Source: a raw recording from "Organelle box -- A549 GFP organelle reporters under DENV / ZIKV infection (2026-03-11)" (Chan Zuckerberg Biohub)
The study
Live A549 human lung adenocarcinoma cells, each well carrying one of six GFP-tagged organelle markers, were imaged in 3D on a spinning-disk confocal under Dengue virus, Zika virus or uninfected conditions (two uninfected wells).

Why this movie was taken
It is one of nine fields from the Zika well (D6) with GFP-tagged GOLGA2, a Golgi apparatus marker; Dengue (C6) and uninfected (A6, B6) fields are the comparison. It was not chosen for its content and may be uneventful. Left panel: GFP, maximum projection that may not span the full cell depth, gamma 0.7, fixed contrast, brightest parts can saturate. Right panel: the same field in label-free phase, one plane, reconstructed from brightfield. Scale 0.353 µm per pixel. Four frames, at 0, 6, 12 and 18 h after the first frame; filming began a few hours after virus was added, exact delay and dose not given. No channel shows which cells are infected. Cells can move, divide or detach unseen between frames. Bleaching, drift and focus are uncorrected. Fields of one well may overlap and are not independent replicates.

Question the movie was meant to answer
Do the distribution and brightness of the Golgi marker, and the cells' shape and number, change over 18 h in the Zika-exposed well, and does any change differ from uninfected or Dengue wells?

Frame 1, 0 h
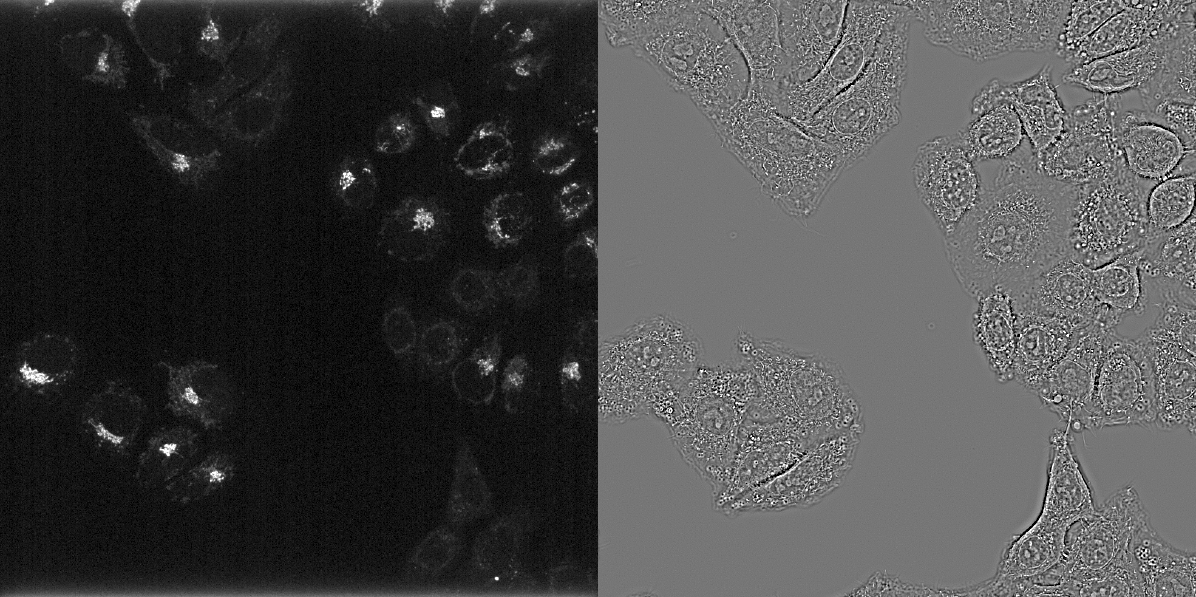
These A549 lung epithelial cells carry tagged GOLGA2 (GM130), a matrix protein on the cytoplasmic face of the cis-Golgi that helps tether incoming ER-derived vesicles and link stacks into a ribbon. In most interphase cells, dynein gathers that ribbon along microtubules near the centrosome, beside the nucleus. Zika replicates on remodelled ER membranes, and its new virions pass through the Golgi, where glycans are processed and furin cleaves prM. The experiment asks whether that traffic, or the cell's response to it, alters the Golgi before or alongside changes in cell shape and number.

A few hours after virus addition, the cells form flattened, cohesive islands with free space to spread into, and phase shows intact nuclei and no widespread rounding or detachment. Many cells hold GOLGA2 in a compact, granular juxtanuclear cluster. Several in the crowded right-hand island instead have it in pieces strung around the nucleus, and one cell in the close-up has two separate clusters. Others show only a faint perinuclear haze, probably from low tag expression or a Golgi outside the projected depth. This early dispersal could be ordinary variation, cell-cycle state or an early infection effect; without an infection marker, it is simply the baseline for later frames.

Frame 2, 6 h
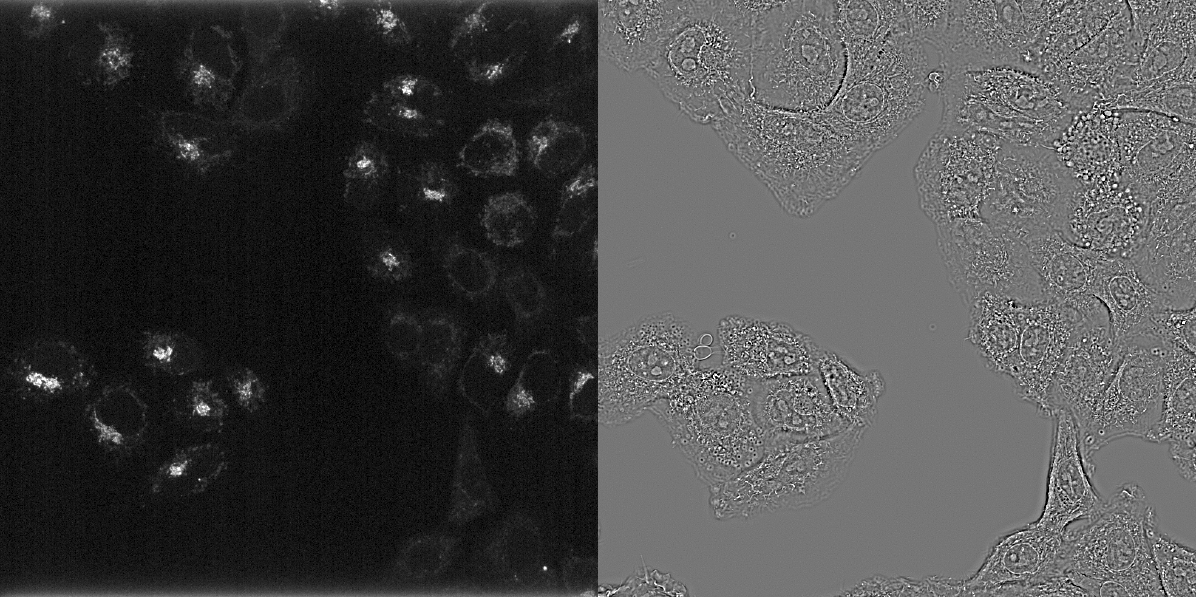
Most cells keep their Golgi assembled while spreading and rearranging: GOLGA2 remains a compact juxtanuclear cluster in most well-labelled cells, and phase shows the upper island touching its right-hand neighbour. The lower-left island now has six Golgi clusters instead of five, and phase outlines six cells, so one has probably divided unseen. At the far right, two compact, raised cells with split Golgi at 0 h have flattened, and GOLGA2 at their positions now lies mainly on one side of the nucleus, so dispersed Golgi can reassemble.

The notable exception is a neighbouring pair in the right island filled with coarse, round, phase-distinct bodies. The lower cell already had prominent granules at 0 h; the upper has changed more. Both had GOLGA2 in perinuclear pieces, and their brightest parts have since faded, leaving a more even rim, especially in the lower cell. Zika causes ER-derived vacuolation in other cells (PMC6971992), but an adjacent pair in an uninfected well carries similar coarse bodies at this same time. Virus is therefore not needed to explain them; lipid droplets, swollen endosomes or stress remain possible. Nearby cells with ring-like Golgi lack obvious vacuoles, so dispersal alone does not predict this state.

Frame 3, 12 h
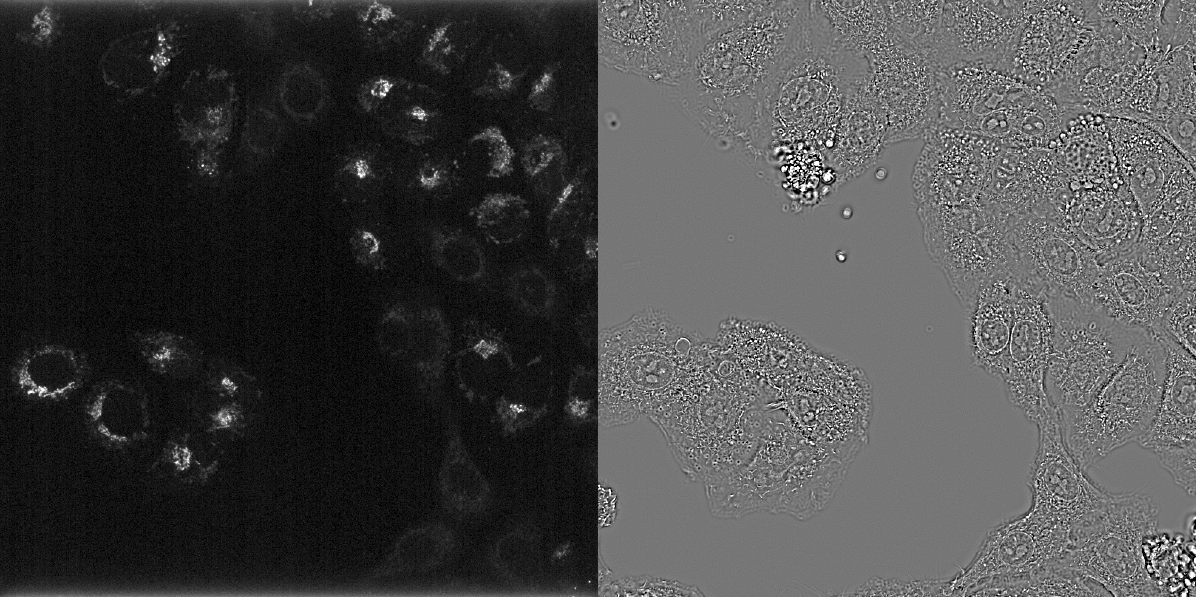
Cell death has now begun in this field. At the free tip of the upper island the broad lamella is gone, replaced by a shrunken, blebbed remnant shedding round fragments, and another lies at the lower right. At the tip, GOLGA2 is reduced to scattered puncta over the corpse. This looks like apoptosis, in which caspases are known to cleave several golgins. The tip cell with a compact Golgi at 6 h is the likely casualty, although its neighbour has also moved and a floating corpse could have landed there. The surviving cell pressed against the remnant has an intact nucleus, but its GOLGA2 has loosened into a dim, granular haze.

The vacuolated pair did not die, but the two have diverged. The upper cell is still packed with coarse bodies, while its GOLGA2 has gathered into a brighter crescent; the lower cell has lost most of its bodies, and its Golgi is still dim and dispersed. Vacuolation was therefore not leading quickly to death, and Golgi regathering does not track loss of the bodies.

The lower-left island keeps six Golgi. In its leftmost cell the ribbon has spread around an intact nucleus, from about a third of its circumference to about two thirds. Perinuclear Golgi rings also occur in uninfected wells, so ordinary remodelling could explain this as well as infection or stress.

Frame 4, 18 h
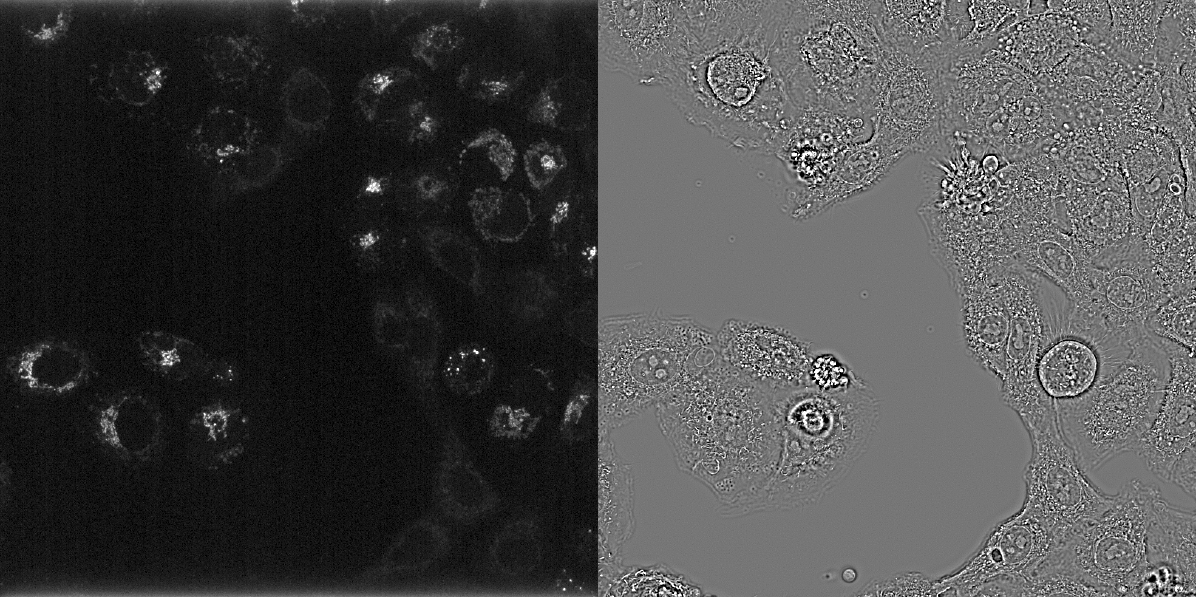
The culture now holds probable division and death side by side. In the right island a cell has rounded up to about 21 µm, still anchored by retraction fibres, and its GOLGA2 crescent has broken into bright puncta over faint haze. This is most likely mitosis: CDK1 phosphorylates GM130 and helps dismantle the ribbon (PMC8581157). Unlike the shrunken corpses, this cell is smooth and unblebbed.

The lower-left island has apparently lost a cell to apoptosis: a blebbed remnant keeps only a few GOLGA2 specks. Six organised Golgi have become four, so this remnant accounts for only one of the two missing. A surviving cell's Golgi encircles a dense, ring-bordered body that could be the other cell, engulfed, or a vacuole. New blebs on the right island overlie a still compact Golgi, so they mark either early death or debris on a living cell.

In the upper island one cell's nuclear region has drawn into a sharply bordered, roughly 20 µm mass within its spread lamella. GOLGA2 still rims this mass, with a cluster at one side, so it is probably the cell's own perinuclear body contracting before death or mitosis. Living cytoplasm spreads at the tip beside the persisting corpse.

The vacuolated pair has lost nearly all its coarse bodies; the upper cell keeps a broad GOLGA2 crescent, the lower a faint ring. No Golgi collapse is shared across the field.

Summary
GOLGA2 (GM130) marks the cis-Golgi, which receives ER cargo and is normally gathered near the centrosome by dynein. Zika virions formed at the ER must pass through the Golgi, so infection could alter its organisation, directly or through stress. At 0 h, these A549 cells formed healthy-looking islands in which compact juxtanuclear Golgi coexisted with ring-like or fragmented ones. By 6 h, the cells had spread, and two neighbours with dispersed GOLGA2 had filled with coarse bodies. By 12 h, shrunken, blebbed remnants signalled cell death; of the coarse-bodied pair, the lower cell had largely cleared, while the upper kept its bodies but had a brighter Golgi crescent. In the lower-left island, one ribbon had opened into a perinuclear ring. At 18 h, a rounded, probably mitotic cell held scattered GOLGA2 puncta, another cell had apparently died in the lower-left island, an upper-island cell had contracted around its nucleus, and the pair's coarse bodies were nearly gone. Most well-labelled cells still had organised Golgi.

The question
Yes for individual cells; no Golgi change specific to Zika is shown. Golgi distribution changed in the lower-left ring (6 to 12 h), the coarse-bodied pair and the probable mitosis, without a collapse shared across the field. The field's summed GOLGA2 signal fell about 13%, and the brightest regions' share of it fell from 57 to 43%. Three uninfected fields changed by +37, −17 and −8%, and in one the bright share fell from 66 to 49%, so this drop lies within their range; bleaching, focus and saturation also limit it. Rings, faint cells and reversible coarse bodies occur without virus. Blebbed remnants are the clearest candidate difference: they were present at 18 h here, in a second Zika field and in a Dengue field, while the three uninfected fields showed at most a small granular remnant then. Few fields, one well per virus and no infection marker leave that suggestive only. Net cell number is obscured by movement, death and unseen division.

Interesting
1. Coarse bodies were reversible: prominent in the pair at 6 h, retained mainly by the upper cell at 12 h, nearly gone at 18 h. An uninfected pair also had them at 6 and 12 h and had lost most by 18 h, arguing against a Zika-specific cause. Swollen endosomes, ER or lipid storage remain possible. Confidence is good for the change, low for the identity. Test with ER, lysosome and lipid dyes.

2. Two sharply bordered bodies at 18 h probably differ in kind. The upper-left one, about 20 µm, is rimmed by its cell's own GOLGA2 and is probably a contracted perinuclear region. The lower-left one, about 15 µm across, is encircled by Golgi beside a corpse, where two organised Golgi vanished but only one remnant is visible; it could be an engulfed cell. Confidence is low. Test with DNA and membrane labels and frequent 3D imaging.

3. Several right-hand cells keep only faint perinuclear GOLGA2 throughout, including the tapered lower-right cell. Similar faint cells occur in uninfected wells, suggesting stable low tag expression rather than progressive Golgi loss. Confidence is moderate to good. Test with antibody against endogenous GM130 and a second Golgi marker.

